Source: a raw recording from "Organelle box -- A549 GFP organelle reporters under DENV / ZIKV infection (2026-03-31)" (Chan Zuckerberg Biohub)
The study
Live A549 human lung adenocarcinoma cells, each well carrying one GFP-tagged organelle marker, were imaged in 3D on a spinning-disk confocal every 6 h, in two uninfected replicate wells, one Dengue-infected well and one Zika-infected well. The collection lets organelle reporters be compared with and without infection.

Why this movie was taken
It is one field of uninfected control well B5, no virus added; the other CLTA control well is A5. Left: GFP-tagged CLTA, a marker for clathrin-coated vesicles, as a maximum projection that may not span the whole cell depth. Right: label-free phase of the same field, one plane, reconstructed from brightfield. Scale 0.352 µm per pixel. Only 4 frames, at 0, 6, 12 and 18 h after the first; the archive says filming began a few hours after virus was added to the infected wells. Cells can move, divide or detach unseen between frames. Fluorescence is shown at gamma 0.7 with fixed contrast, and the brightest parts can saturate; bleaching, drift and focus are uncorrected. Fields of one well may overlap. The field was not chosen for what it shows and may be uneventful.

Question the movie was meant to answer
In uninfected cells, what do the CLTA signal and the cells look like over 18 h, and does anything change, as a baseline for the infected wells?

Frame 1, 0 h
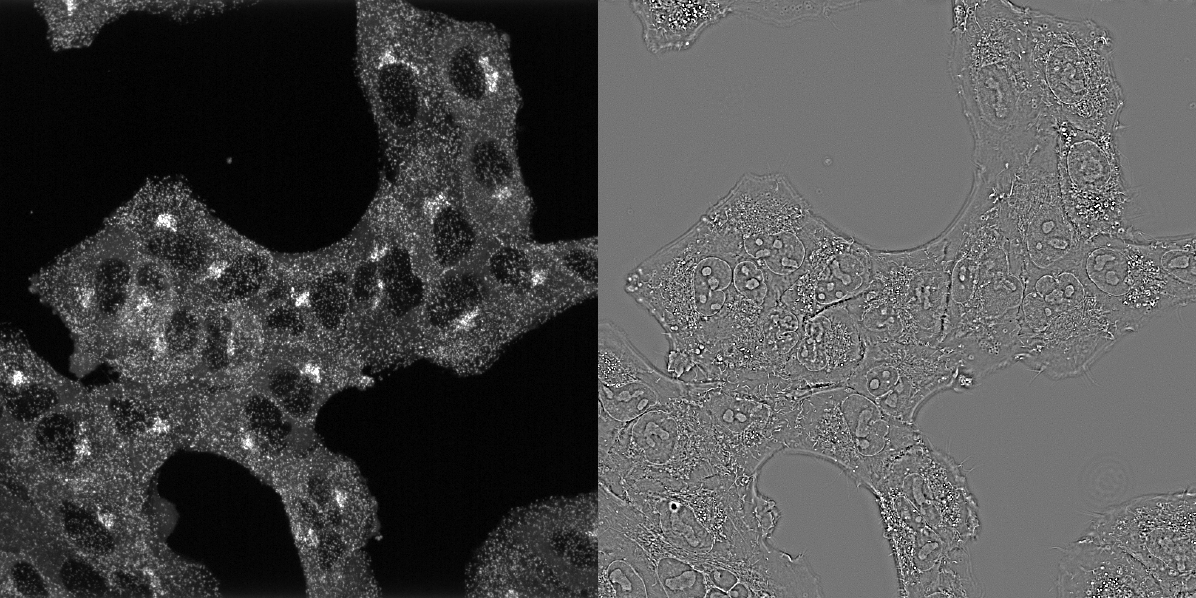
These A549 lung carcinoma cells are sorting membrane cargo with clathrin at two main sites, and tagged light chain A (CLTA) reports both. Clathrin triskelia, each three heavy chains with bound light chains, assemble from the cytosol into cages that help bend membrane into buds. At the plasma membrane they internalise receptors and nutrients; at the trans-Golgi network and endosomes they sort cargo such as lysosomal enzymes. In other work, individual coats form and uncoat within about a minute, so frames 6 h apart can show only how the pool is distributed, not single vesicles.

Here the pool looks like that of healthy interphase cells. Fine CLTA puncta, probably coated pits and vesicles, cover each cell, and most cells have one dense cluster beside the nucleus, probably trans-Golgi and nearby endosomes. The haze between puncta fits unassembled clathrin. Nuclei exclude that haze; puncta over them probably lie on membrane above or below, merged by projection. Phase shows intact nuclei with prominent nucleoli, granular cytoplasm and no obvious rounded mitotic or dying cells. The cells form cohesive, subconfluent islands with free edges, leaving room to spread, migrate and divide.

Dengue and Zika are known to enter largely by clathrin-mediated endocytosis; this virus-free well tests how much the pattern shifts through growth and time alone.

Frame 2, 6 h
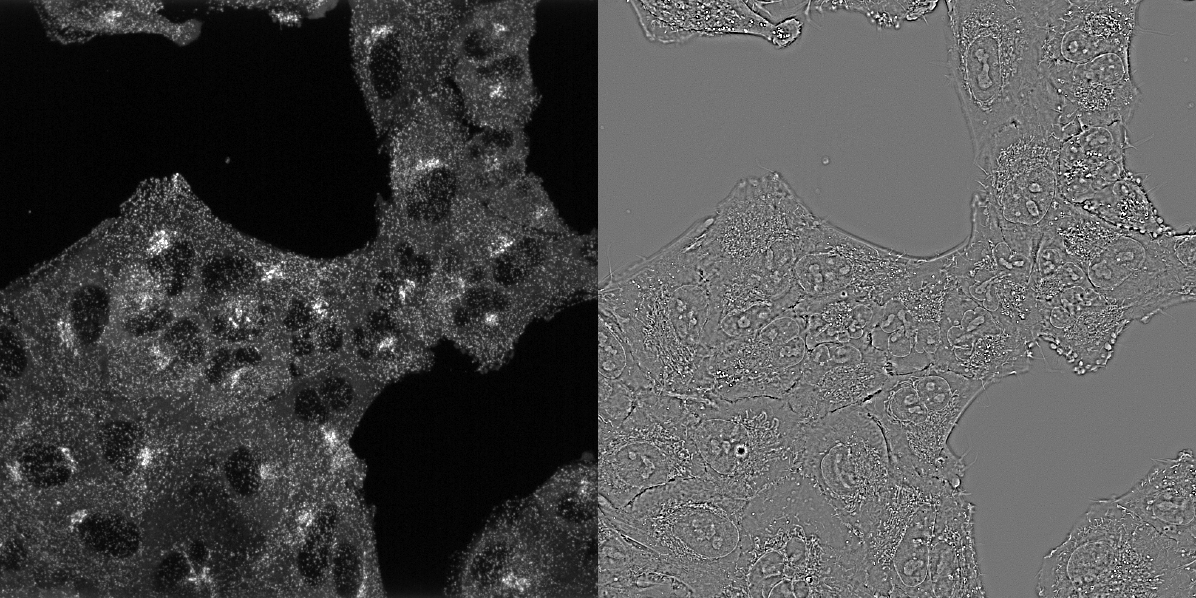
The cells have spread and moved into the free space, closing the bay within the lower island (about 1,660 µm²) and the smaller cleft at its side, so separate lobes now form a continuous sheet. This is probably lamellipodial crawling plus cell flattening. Where the bay was, a broad CLTA haze with sparse puncta and no nucleus fits a thin lamella, although clathrin pits could also be locally scarce there. Two short stretches of margin pulled back, one leaving a concave edge beside beaded, granular phase contrast, but gained ground exceeds lost ground about eightfold.

Division is the likely source of new small nuclei in the upper arm. Two large nuclei lay along its outer side at 0 h; now smaller ones lie there, one pair with separate CLTA clusters on opposite sides, as expected of daughter cells, though no mitosis was captured. Paired outlines in mid-island are weaker evidence: one pair was already present at 0 h, and several share one cluster, as in lobed or binucleate cells.

Clathrin sorting looks intact: puncta persist, and most cells keep a bright juxtanuclear cluster. Some clusters are looser or curve along the nucleus, variation that belongs in the virus-free baseline.

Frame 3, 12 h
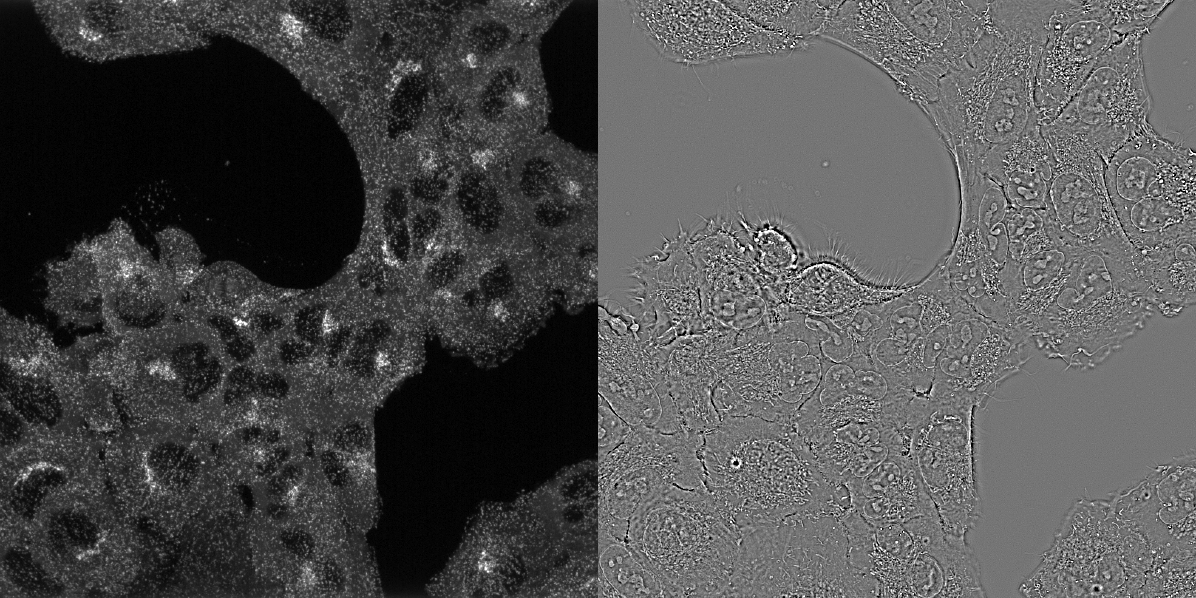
The island is now pulling in along its free margin facing the open bay, while the cells above spread and merge. Where a broad front stood at 6 h, cells have contracted by up to about 15 µm into smooth lobes, and phase shows hair-like retraction fibres, membrane tethers still anchored where the cells had been attached. CLTA puncta lie beyond the new edge, on ground those cells covered, so some clathrin probably stayed behind in tethers or at adhesions, perhaps as flat coats.

One domed cell on this edge is probably in metaphase: it has no clear nucleus or perinuclear cluster, and CLTA haze flanks a thin dark band, as expected if chromosomes exclude it. In other work, clathrin with TACC3 and ch-TOG crosslinks and stabilises kinetochore microtubules (PMC4489650), and the Golgi disperses in mitosis. Its refractile neighbour could be rounding or blebbing.

Above, the separate island has joined the arm, bounded by a smooth concave edge, probably under actomyosin tension. Most other cells keep puncta and juxtanuclear clusters. Some clusters are crescents around the nucleus, but this is not a new state: one nucleus in the upper arm, probably the same cell, has carried such a cap since 0 h.

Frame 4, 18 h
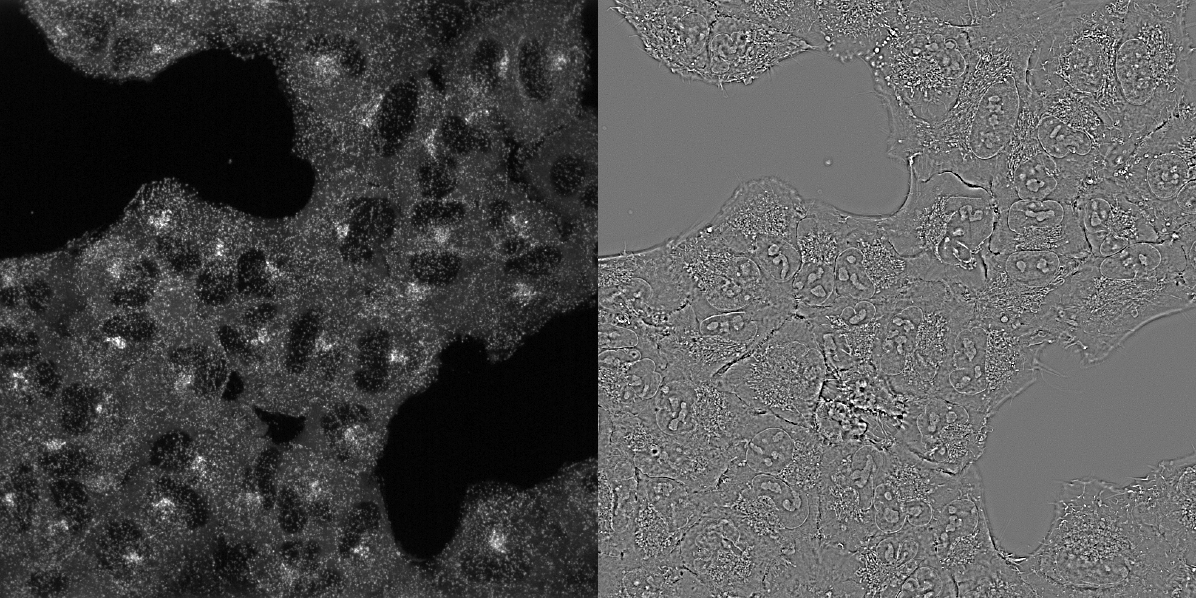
The sheet has reversed its earlier retraction. Cells along the retracted margin have respread over about 93% of the ground given up, and with the advancing arm they fill much of the bay; the dense fringe of retraction fibres is gone. The gap on the arm's outer side has shrunk to a narrow strip, and the separate lower island now touches the main sheet. In the new front, CLTA puncta line up in short radial rows, perhaps along adhesions or stress fibres.

The suspected metaphase cell is gone. Close-set nuclei with their own CLTA clusters lie near its former place, which fits completed division and Golgi reassembly, though neither was seen.

Within the sheet, a crumpled, high-contrast mass lies across two new CLTA-free openings, about 35 and 107 µm², where cells lay at 12 h. Fine fibres span the larger one. Cells have probably retracted or been lost there, and the mass may be a dead or extruding cell, or debris that settled there; neighbours keep their puncta.

Over 18 h, migration, crowding and probable division reshape the sheet, but the punctate and juxtanuclear pattern persists. Isolated death and looser clusters therefore cannot alone indicate infection.

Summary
These A549 cells use clathrin to sort cargo at the plasma membrane and at the trans-Golgi and endosomes. CLTA reports both as fine puncta, probably coated pits and vesicles, and a dense cluster beside most nuclei. Individual pits are known to turn over in about a minute (PMC2731173), so persistence here describes the pool, not individual vesicles.

At 0 h the cells form islands with open bays. By 6 h spreading has closed the lower bay, and smaller nuclei with opposed clusters in the upper arm suggest recent division, while several mid-island pairs look like lobed or binucleate cells. At 12 h the margin facing the open bay has pulled back, leaving retraction fibres and CLTA puncta behind, with one probable metaphase cell and a rounded or blebbing neighbour. The separate island above has joined the upper arm. By 18 h the retracted margin has respread, the separate lower island touches the sheet, and a probable dead or extruding cell, or settled debris, lies across two new openings in the sheet. Through all this, most cells keep their puncta and juxtanuclear clusters.

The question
The movie partly answers it. All four frames show the same basic CLTA pattern: puncta across the cells, haze excluded from nuclei, and a cluster beside most nuclei. What changes is the arrangement of cells, which cover about 55% of the field at 0 h and 77% at 18 h, through spreading (6, 18 h), retraction and probable mitosis (12 h), and crowding with possible isolated death (18 h). Cluster shape varies too, with crescents present from 0 h.

CLTA does get dimmer. Puncta contrast and the brightest clusters both fall by roughly 30% while the dimmest haze barely changes; saturation at 0 h makes the cluster fall an underestimate. Two other control fields, one in each control well, show a similar decline, so it belongs in the baseline. Bleaching over a constant background, or focus, could explain it, so it is not evidence of less clathrin. A few fields at 6 h intervals cannot give endocytic rates, division frequency or well-to-well variation, nor show an infection effect without infected wells.

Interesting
1. CLTA puncta remain outside the retracted edge at 12 h, and none were found on nearby ground the cells had not covered in these frames. Clathrin may persist in adhesion-linked flat coats, in tethers or in shed membrane. In other cells, flat clathrin plaques carry integrin αVβ5, whereas migratory retraction fibres carry αVβ5 but hardly any of the adaptor AP2 (PMC10920918), which favours flat coats slightly. The puncta are clear, their identity is not. TIRF imaging with AP2, integrin αVβ5 and membrane markers would separate these.

2. The retracted front regains about 93% of its lost ground by 18 h, matches its 6 h outline on the outer side and advances beyond it toward the arm. Surviving tethers or deposited matrix may guide respreading, as known for daughter cells that reoccupy their mother's footprint (PMC7614879). The return is clear, guidance is speculative, and general spreading could explain it. Imaging every few minutes, with laser cutting of tethers or fibronectin labelling, would test it.

3. A crescent of CLTA caps what is probably the same nucleus in the upper arm at 0, 6 and 12 h. The trans-Golgi may hold one side of a nucleus for hours while its coats turn over within minutes. I am sure of the shape, and moderately sure it is one cell. TGN46 labelling with tracking every few minutes would test it.

